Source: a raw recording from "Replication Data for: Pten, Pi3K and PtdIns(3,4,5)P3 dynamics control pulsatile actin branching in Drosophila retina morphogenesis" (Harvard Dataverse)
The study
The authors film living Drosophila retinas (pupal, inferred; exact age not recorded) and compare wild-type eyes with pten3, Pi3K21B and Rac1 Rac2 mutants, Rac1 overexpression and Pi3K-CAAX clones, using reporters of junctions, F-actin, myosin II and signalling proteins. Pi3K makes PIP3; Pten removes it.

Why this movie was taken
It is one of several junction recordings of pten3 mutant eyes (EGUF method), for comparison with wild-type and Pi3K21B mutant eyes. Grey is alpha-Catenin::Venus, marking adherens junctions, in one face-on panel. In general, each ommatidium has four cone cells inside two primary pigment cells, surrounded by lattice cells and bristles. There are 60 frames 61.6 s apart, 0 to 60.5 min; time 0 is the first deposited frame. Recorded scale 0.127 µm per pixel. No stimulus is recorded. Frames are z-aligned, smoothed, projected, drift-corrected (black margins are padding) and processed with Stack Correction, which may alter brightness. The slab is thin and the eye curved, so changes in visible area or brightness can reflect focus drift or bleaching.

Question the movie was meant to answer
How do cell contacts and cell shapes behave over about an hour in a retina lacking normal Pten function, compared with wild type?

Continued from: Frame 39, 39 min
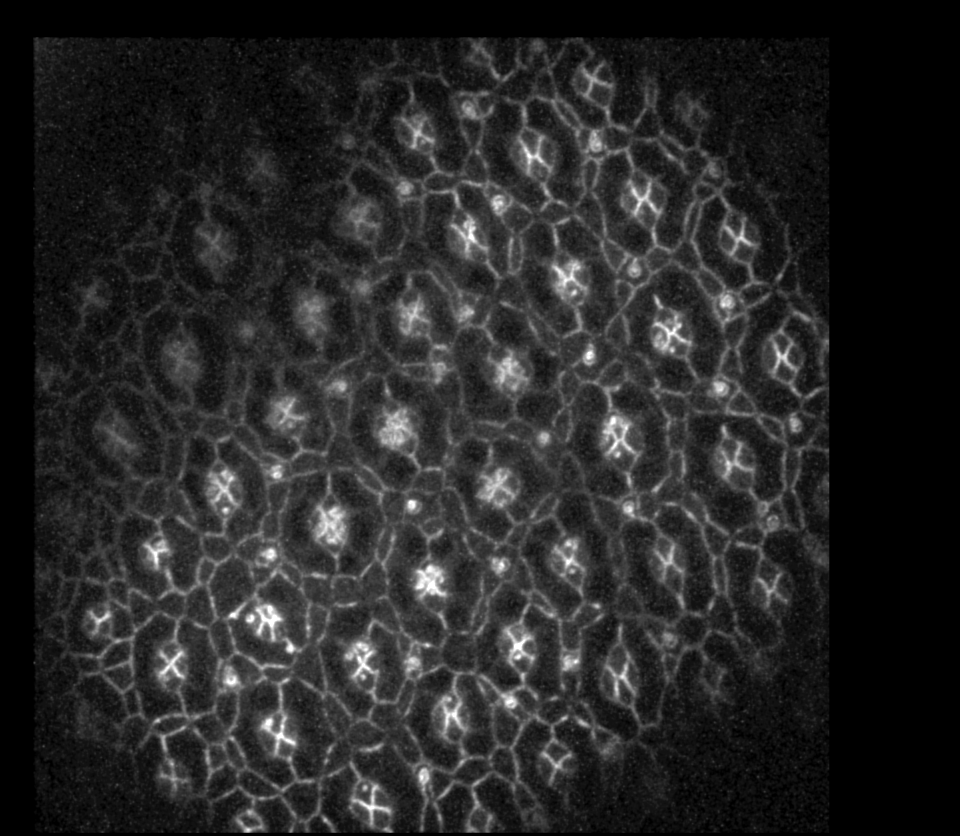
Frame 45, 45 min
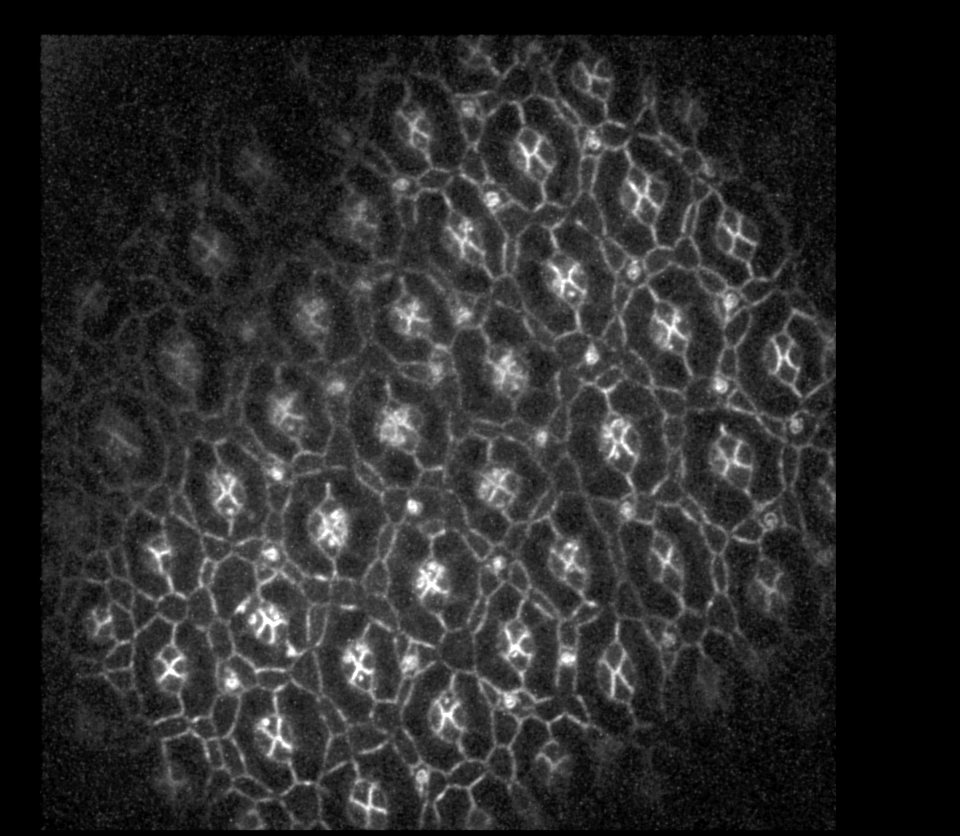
The lattice changes gradually again over these 6 minutes, and neighbouring parts of it change in opposite directions. On either side of the bristle just right of the ommatidium below centre, strip-like apices whose paired edges lay close together at 39 minutes open into fuller lens shapes, most clearly from about 43 minutes onward. Lower contractility in these cells, or actin assembly pushing their edges apart, could do this, though a depth change may add to it. Over the same minutes the lens-shaped apex above the ommatidium to the right of centre flattens back toward the primary-cell seam, losing roughly a quarter of its area, so it has now gone from slim to broad and back toward slim. The lower-centre ladder-like pair meanwhile keeps its boxy form, so lattice cells are not changing in step. I see no completed neighbour exchange.

Cone contacts persist and the contorted cluster keeps its defect. The ommatidium up and to its left still has a three-armed contact as focus drifts, making a second stable patterning defect more likely, and the one directly left of the cluster also keeps three arms. Ommatidia along the lower right margin fade while some central cone contacts sharpen slightly, consistent with a shallower slab rather than junction loss.

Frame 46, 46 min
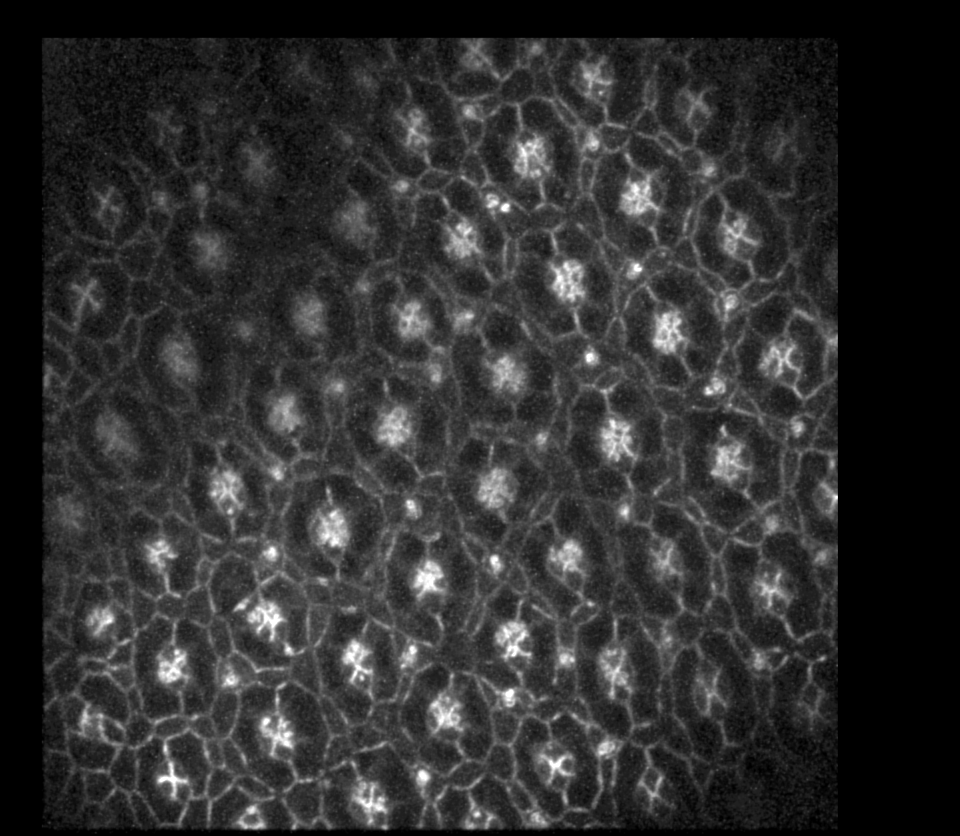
The lattice shows no convincing remodelling in this minute. The small lens-shaped apex toward the lower right persists, and at least one of the strip-like cells beside the bristle below centre still has separated edges after another abrupt focus change. That makes its widening by 45 minutes somewhat more likely to be real. The ladder-like pair is too faint now to judge small changes.

Whole ommatidia, pigment-cell outlines and bristles emerge together around the left, lower and right margins, while X-shaped cone contacts become obscured by mottled α-Catenin signal in many groups. This fourth sudden change of its kind best fits the slab moving deeper. The mottling now fills much of each cone region, so it probably comes from membrane or contacts below the main junctions, not from cone junctions breaking down within a minute.

The contorted cluster keeps its defect. The ommatidium up and to its left is mottled too, so this frame adds little to the case for a second defect.

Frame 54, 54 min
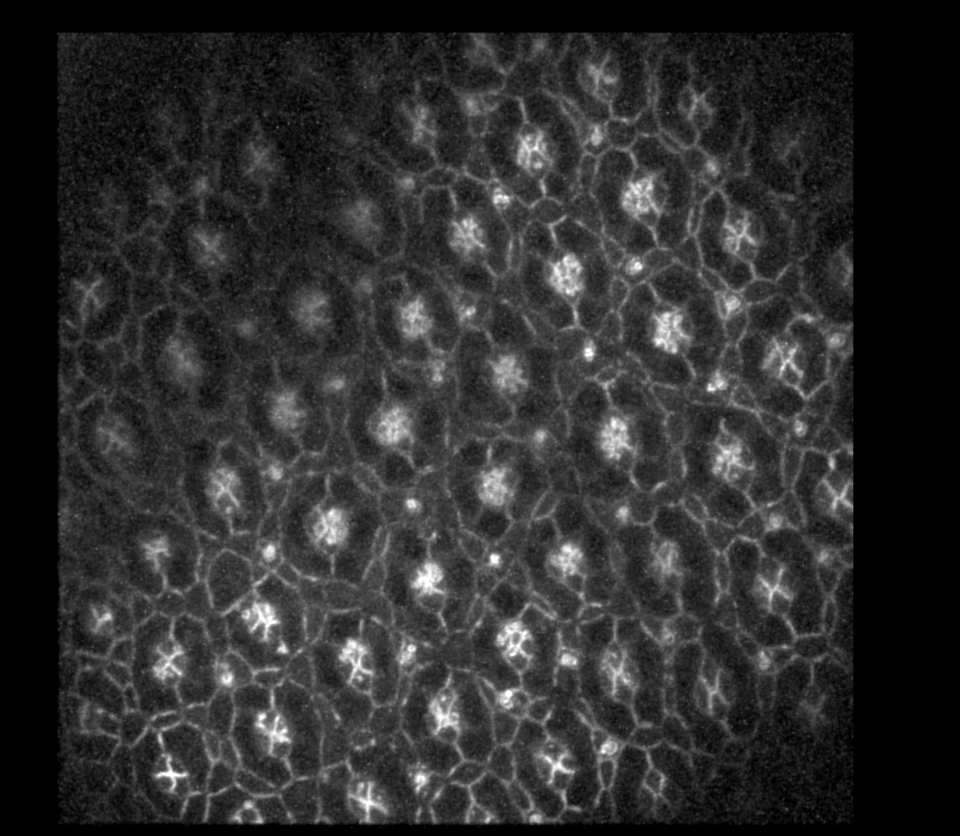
The lattice makes one clear local adjustment in these 8 minutes and otherwise keeps its arrangement. Where the contorted ommatidium meets the broad, rounded cell up and to its left, a bright wedge of α-Catenin persists to about 49 minutes, then gradually weakens; by 54 the border there is a thinner, straighter and more continuous line. Probably this contact lengthened, spreading its cadherin–catenin complexes along more membrane, with actin pushing it out or tension straightening it; a depth change could contribute. The lens-shaped apex above the ommatidium to the right of centre flattens further, becoming slim against the primary-cell seam again. I see no completed neighbour exchange.

The lower-centre pair stays too faint at this depth to judge its outline, although its lower border and position are unchanged. Some left-hand cone groups regain clearer X-shaped contacts, fitting a slowly shallower slab. The contorted cluster keeps its defect. The ommatidium directly to its left still looks three-armed, while its upper-left neighbour is blurred and adds nothing here. Attributing these patterns to pten loss still needs the wild-type comparison.

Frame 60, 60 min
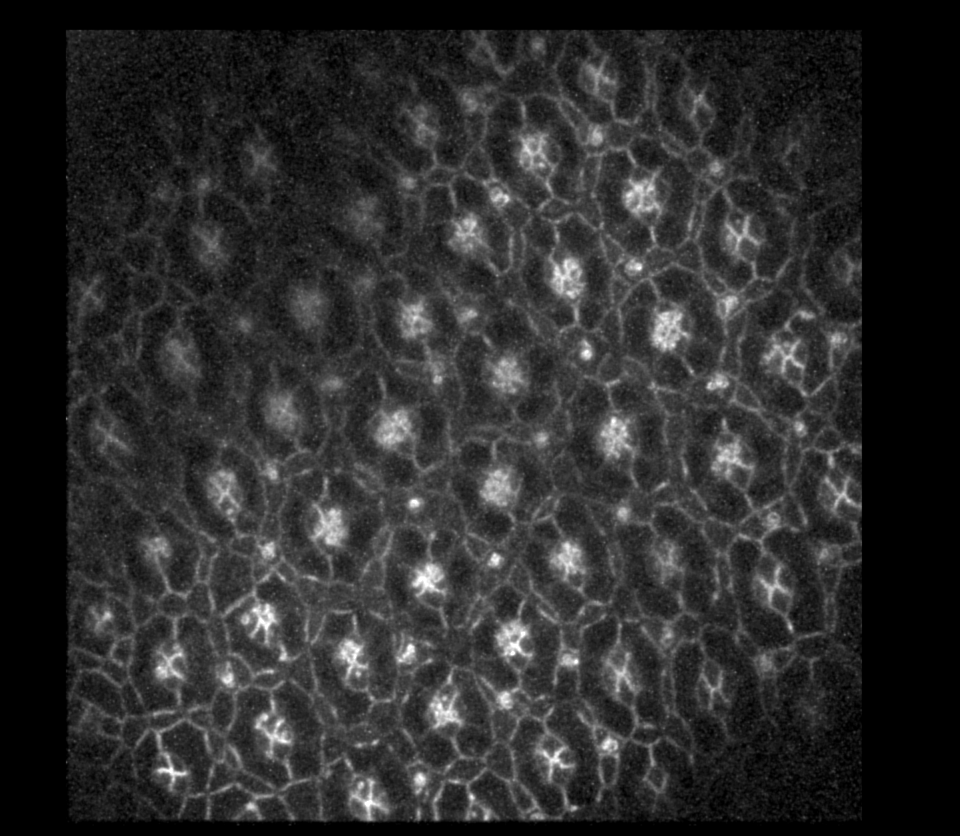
The lattice ends the hour with one cell clearly re-expanding and no completed neighbour exchange. Just above the ommatidium to the right of centre, where the seam between the primary cells meets the lattice, the slim lens-shaped apex at 54 minutes opens again: its far edge moves away from the seam and its side contacts lengthen, so that by 60 it is a broader polygon above a Y-shaped junction. This is the second time this cell has widened within the hour, the first being after about 18 minutes, with a return to a slim shape between. Alternating contraction and relaxation or protrusion at its edges would produce this, and because focus changes little over these last minutes, a depth effect is a less likely explanation. Two widenings suggest a fluctuation lasting half an hour or so, but are too few to call a rhythm.

Cone cells keep their contacts where they can be seen, and the contorted cluster its defect. Left and lower-right margins dim slightly while a few cone crosses sharpen, fitting slow focus drift.

Over the hour, then, this pten3 lattice fluctuates around largely stable connections. Whether those fluctuations are abnormal needs measured contact lengths from matched wild-type eyes.

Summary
This pten3 retina is a sheet of cells joined by adherens junctions. Actomyosin presumably shortens the contacts and actin assembly lengthens them, with α-Catenin linking cadherin to the actin. Neither force is visible here. Most ommatidia keep four cone cells within two primary cells throughout the hour, while individual lattice apices swell and shrink. In the lower centre, the left cell of a boxy pair grows by about half to 11 min, shrinks to half of that peak by about 31 to 33 min, rounding on the way, and starts to re-expand by 36 to 38, always keeping the contact with its partner. A lens-shaped cell above the seam of an ommatidium right of centre follows its own course: slim to about 17 min, twice as large by 23 and still broad at 36, slim again by about 53, then reopening by 60. Another apex flattens by 13 min, strip-like cells near a bristle widen by 45, and a junctional wedge thins to a line by 54. Cells change out of step, and no completed neighbour exchange or cell loss is evident. Sudden changes at 14, 28, 39 and 46 min are best explained by focus. At 60 min mottled signal obscures many cone contacts, so that is not evidence of junction breakdown.

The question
The movie answers this partly. It shows that pten3 lattice apices and contacts fluctuate over tens of minutes while connections largely persist; the boxy pair before 38 min and the lens-shaped cell are the best evidence. Cone contacts look steadier in the frames where they are in focus, such as 0, 14 and 36 min. The comparison with wild type stays open. In the wild-type α-Catenin recording from the same study, lattice cells also change shape over minutes, and an automatic outline of apices gave a similar typical swing, about 30% of area over 26 min in both. But that eye has a more crowded lattice and so may be younger, some automatic outlines are not real cells, and contact lengths were not measured. A difference in the size, rate or balance of contact lengthening and shortening could easily be missed this way. Focus steps, clear at 39 and 46 min, limit judgement of small changes, so the movie cannot show whether losing Pten alters these dynamics.

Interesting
First, three neighbouring ommatidia have unusual cone contacts: one contorted, one three-armed from 0 min onward, and one three-armed once it comes into focus at 39 min. Three arms suggest three cone cells instead of the usual four [PMC2737617]. Three-armed or malformed groups also appear in two other pten3 recordings, while I saw none among the legible cone groups of one wild-type recording, so a link to the mutant background is plausible, though three mutant eyes and one control do not prove it. Confidence is high that the first two are abnormal, moderate for the third. Counting cone nuclei with Cut staining in many pten3, control and Pten-rescued eyes would test it.

Second, mottled rosettes replace clear cone crosses as the slab seems to deepen. Wild-type eyes show the same rosettes in the middle of the field and crosses toward the edge, so they probably reflect depth and not pten loss. They might be photoreceptor junctions beneath the cone cells, or deeper cone membrane. Confidence is moderate to high for depth, low for identity; full-depth stacks with photoreceptor and cone markers would decide.

Third, the boxy cell and the lens-shaped cell each roughly double or halve in apical area without visibly losing neighbours, so contraction and expansion may alternate locally around stable contacts, over roughly half an hour. Confidence is moderate to high for the shape changes, low for the cause and for any regular period. Imaging myosin II and F-actin with laser cuts of these edges, in both genotypes, would test it.

